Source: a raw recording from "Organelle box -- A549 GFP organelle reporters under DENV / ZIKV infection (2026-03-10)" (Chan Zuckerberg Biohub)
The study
Live A549 human lung adenocarcinoma cells, each well carrying one GFP-tagged organelle marker (NPM1, H2BC21, ACTB, SLC3A2 or G3BP1), were imaged in 3D every 6 hours on a spinning-disk confocal in two uninfected wells, a Dengue-virus well and a Zika-virus well.

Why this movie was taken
It is one field of many from a systematic collection following organelles during infection; it was not chosen for what it shows. This field is from the Zika well, D2. Left panel: GFP-tagged H2BC21, a chromatin marker, as the archive's maximum projection, which may not span the whole cell depth; gamma 0.7, fixed contrast, and the brightest parts can saturate. Right panel: label-free phase reconstructed from brightfield, one plane. 0.353 µm per pixel. Four frames, at 0, 6, 12 and 18 h after the first frame; filming began a few hours after virus was added, exact delay and dose not given. No channel reports which cells are infected. Cells can move, divide or detach unseen between frames. There is no correction for bleaching, drift or focus. Companion fields show Dengue-infected and uninfected wells.

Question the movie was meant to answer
In a well given Zika virus, what happens to chromatin, nuclear shape, cell number and cell form over 18 h, if anything?

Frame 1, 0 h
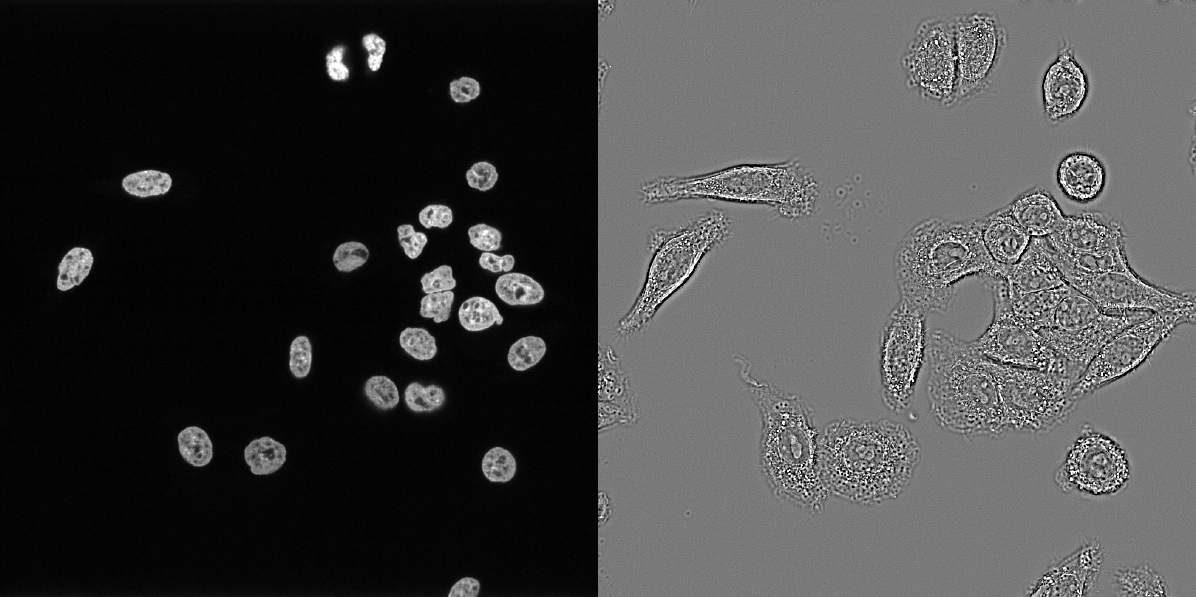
These A549 cells are an adherent epithelial cancer line that spreads, crawls, forms islands and divides roughly once a day in good culture. Tagged H2B is built into nucleosomes, so its signal maps DNA packing: brighter where chromatin is compact, dark in nucleoli, which hold little chromatin. Zika replicates its RNA on cytoplasmic ER membranes, so any effect on chromatin would probably be indirect, through nuclear deformation by replication compartments, cell-cycle disturbance or death.

Most of the roughly two dozen nuclei are in interphase, with mottled chromatin, clear nucleolar voids and smooth edges. The population is still proliferating: two small, very bright nuclei lie in adjoining cells split by a straight boundary, almost certainly sisters just out of mitosis whose chromatin has not fully decondensed. Two isolated cells are rounded, one just above the island and one below it, yet neither has chromatin condensed into chromosomes, so neither is in metaphase; they may be loosely attached, freshly divided or stressed. Elsewhere cells are flat, or elongated as if migrating, and many are packed into one island. Several island nuclei are lobed, and one carries a small bud. Crowding and this line's unstable genome could explain these shapes, and with virus already present for hours and no infection reporter, they cannot be assigned to Zika.

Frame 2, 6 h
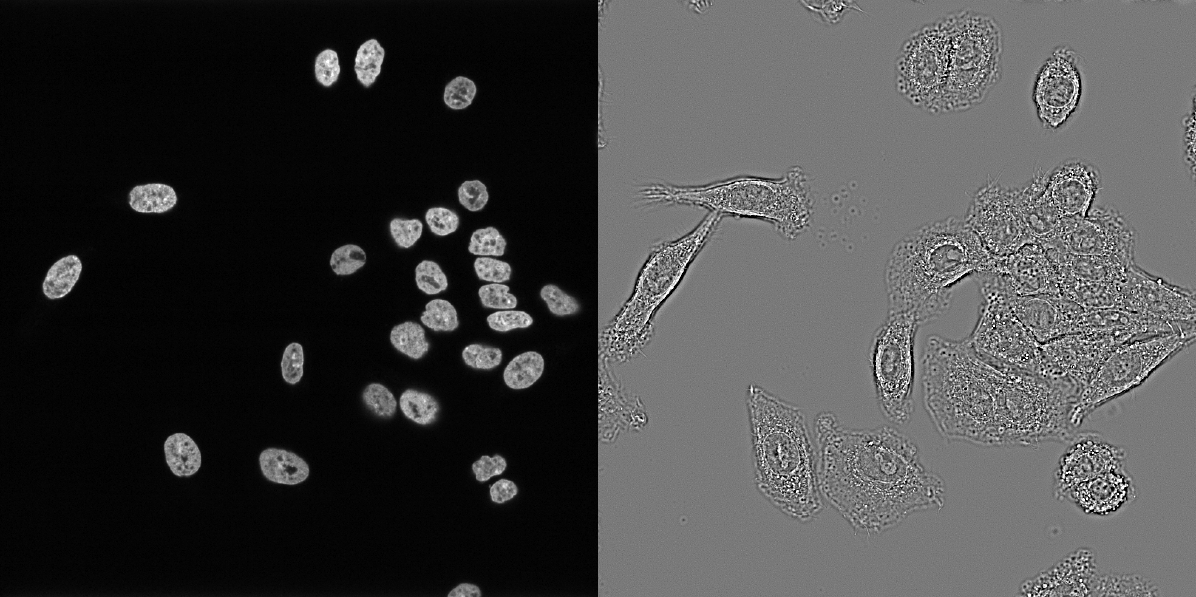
The population keeps growing: the isolated round cell below the island has become two closely apposed cells with small nuclei, so it almost certainly went through mitosis unseen. The daughters' chromatin is already mottled rather than condensed, so they are back in interphase, though one nucleus is lobed. The earlier sister pair has larger, dimmer nuclei, as expected when postmitotic chromatin decondenses and spreads the same histone through more volume. Their return to normal texture supports the recent-division reading.

The rounded cell above the island now touches it and has flattened somewhat, which argues that it was loosely spread, not dying. Island cells have reshuffled, and two more nuclei lie there. Two unseen divisions probably account for them: the two island nuclei with the most H2B at 0 h, one of them the budded nucleus, have no equally H2B-rich successor, and the extra nuclei carry about half as much. Entry across the field edge is the alternative. Several other lobed outlines are smoother, so some irregularity was probably reversible, set by crowding or recent mitosis; the bud cannot be judged, since its nucleus has probably divided. No chromatin collapse or fragmentation is visible; Zika may be absent from these cells or not yet affecting them.

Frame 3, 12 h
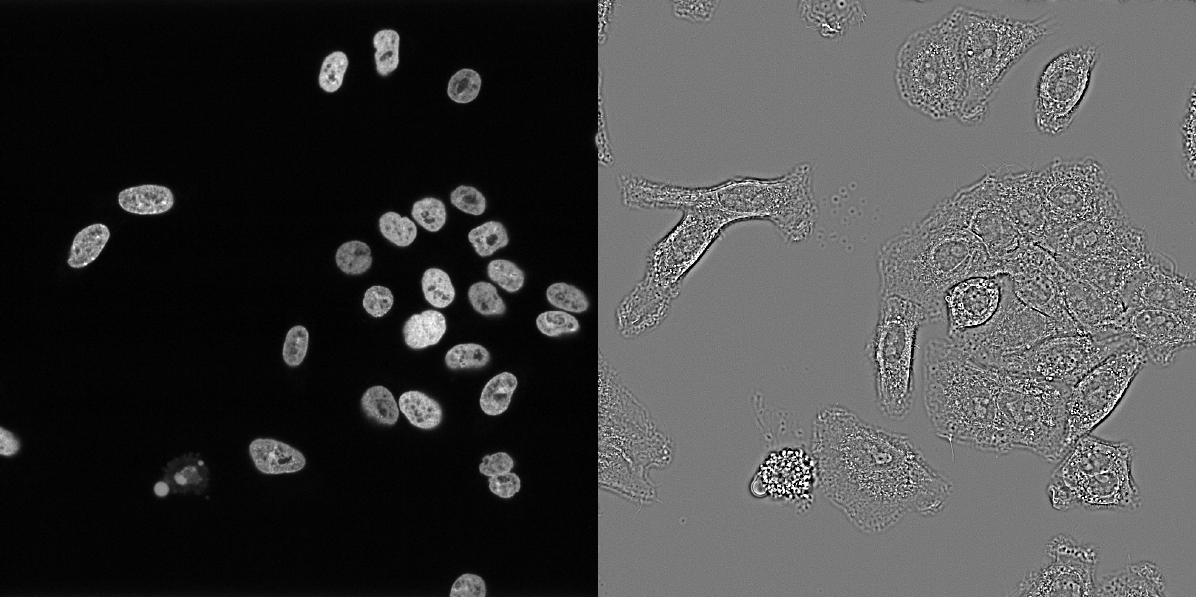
One cell left of the island has died, the first chromatin collapse in this field. Flat and attached at 6 h, it has shrunk into a heavily blebbed ball, and its H2B signal is now a few smooth globules, the largest inside a surface bleb, within a dim remnant. Such packaging of chromatin suggests apoptosis. Zika need not be the cause: in one study A549 cells kept their confluence for six days after low-dose Zika, and virus-induced death appeared only in cells lacking RIG-I (PMC7349056). Blebbed cells with dim, dispersed H2B also occur in an uninfected well, and the flat neighbour looks intact.

The other cells remain healthy, but no new daughter pair is evident, and one nucleus entering at the field edge offsets the death. The rounded cell above the island has spread into it, while a compact cell with a small, mottled interphase nucleus fills the notch in the island's edge; the island has gained no nuclei, so this is probably a resident that rounded up. One island nucleus is large and bright and has nearly lost its nucleolar voids, possibly approaching mitosis. The lower daughters have flattened, but their nuclei now touch inside one outline and one ring of granules, and the only line between them follows the nuclear contact, so they may be overlapping or a binucleate cell after incomplete cytokinesis.

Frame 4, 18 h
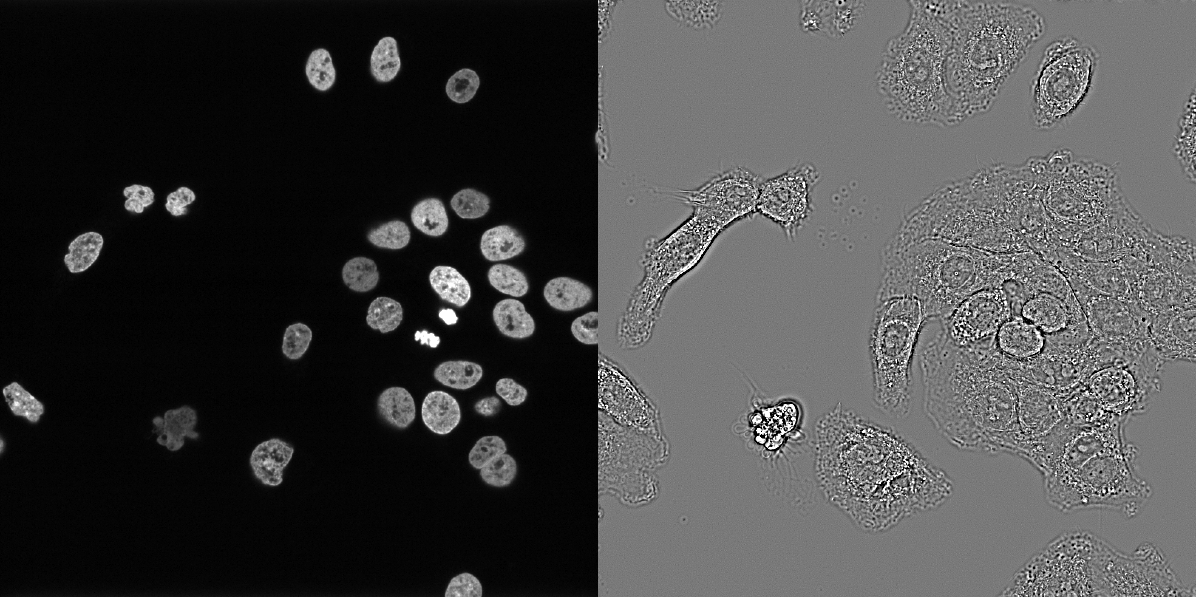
The population is still dividing. The island cell whose nucleus was large and bright at 12 h has become two rounded, abutting cells, each with a compact, near-saturated H2B mass, so it is in late anaphase or telophase. That supports the earlier premitotic reading. The upper of the two elongated cells on the left has given way to two cells joined at a narrow contact, with small lobed interphase nuclei, typical of recent daughters. Two small nuclei at the island's lower right replace the one large nucleus there at 12 h, so they probably come from a third division, though one is dim and perhaps out of plane.

The paired lower nuclei have enlarged and smoothed but still touch within a shared outline; a thin line follows their contact without reaching the cell margin, which favours a binucleate cell. The dying cell has shrunk further; its bright H2B globules are gone, and a faint signal now fills its lobed, blebbed body, so histone is no longer held in compact chromatin, as in late breakdown.

Its flat neighbour now has a deeply indented nucleus, with creased cytoplasm beside the notch. Zika replication vesicles can cluster on one side of the nucleus in A549 cells (PMC13288479) and might press on it, but so could cell contraction, and indented nuclei also occur in uninfected fields. Overall, the field shows continued proliferation and one death, with no population-wide chromatin change.

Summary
A549 cells spread, migrate and divide, and H2B-GFP follows chromatin through that cycle: mottled with nucleolar voids in interphase, compact in mitosis. At 0 h, two compact, bright sister nuclei marked a recent division; by 6 h they were larger and dimmer as their chromatin decondensed. Between 0 and 6 h, an isolated round cell gave rise to a pair of nuclei that touched at 12 and 18 h, perhaps in one cell, and two H2B-rich island nuclei probably divided unseen. The island tightened its contacts and took in a rounded neighbour by 12 h. Its large, bright nucleus at 12 h was probably premitotic, since at 18 h two rounded cells with dense chromatin lay there, in telophase or cytokinesis. An elongated cell on the left and a cell at the island's lower right had probably also divided by 18 h. One flat cell died between 6 and 12 h, collapsing into a blebbed ball with globular chromatin; by 18 h faint H2B filled its shrunken body. Intact nuclei rose from about 24 to 30, mostly through division, with at least one entry across the field edge.

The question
Partly answered. The frames show what the cells did, but not whether Zika caused it. Chromatin stayed mostly normal in all four frames, changing strongly only in division (0 and 18 h) and in one death (12 and 18 h). Nuclear shape varied: several lobed island nuclei at 0 h were smoother by 6 h, whereas one flat cell's nucleus became indented at 18 h. Cell number rose about 1.25-fold, and most cells spread or joined the island; rough counts rose about 1.3- to 1.5-fold in three uninfected fields and 1.4- to 1.9-fold in two other Zika fields, too scattered to show a virus effect. I see no field-wide cytopathic effect within 18 h. Infection could be absent, early or tolerated. The uninfected fields also contain blebbed dying cells, indented or lobed nuclei and paired nuclei, so none of these features here can be attributed to virus without an infection marker.

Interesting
1. The lower daughter pair may be a binucleate cell. A cleft parted the cell bodies at 6 h, but by 12 and 18 h the nuclei touched inside one outline, with a line only along their contact, so the furrow may have regressed. Moderate confidence, since overlapping cells could look the same. Similar tightly apposed pairs persist for 18 h in an uninfected well, so virus is not needed. A membrane label and 5–10 min imaging would test it.

2. The flat cell beside the dying one had a smooth nucleus at 12 h and an indented one, with creased cytoplasm beside the notch, at 18 h. This could reflect one-sided viral replication vesicles, known in A549 cells (PMC13288479), contraction or signals from its dying neighbour. The indentation is clear; its cause is not. Staining for dsRNA or viral envelope protein, with ER and actin, would separate these.

3. Recent daughters often have lobed nuclei (0, 6 and 18 h); the first pair smoothed out by 6 h and the lower pair by 18 h. Uneven gathering of chromosomes at mitotic exit, common in aneuploid lines, may explain this. Moderate confidence from few divisions. Lamin and H2B imaging through mitosis, with and without virus, would test it.

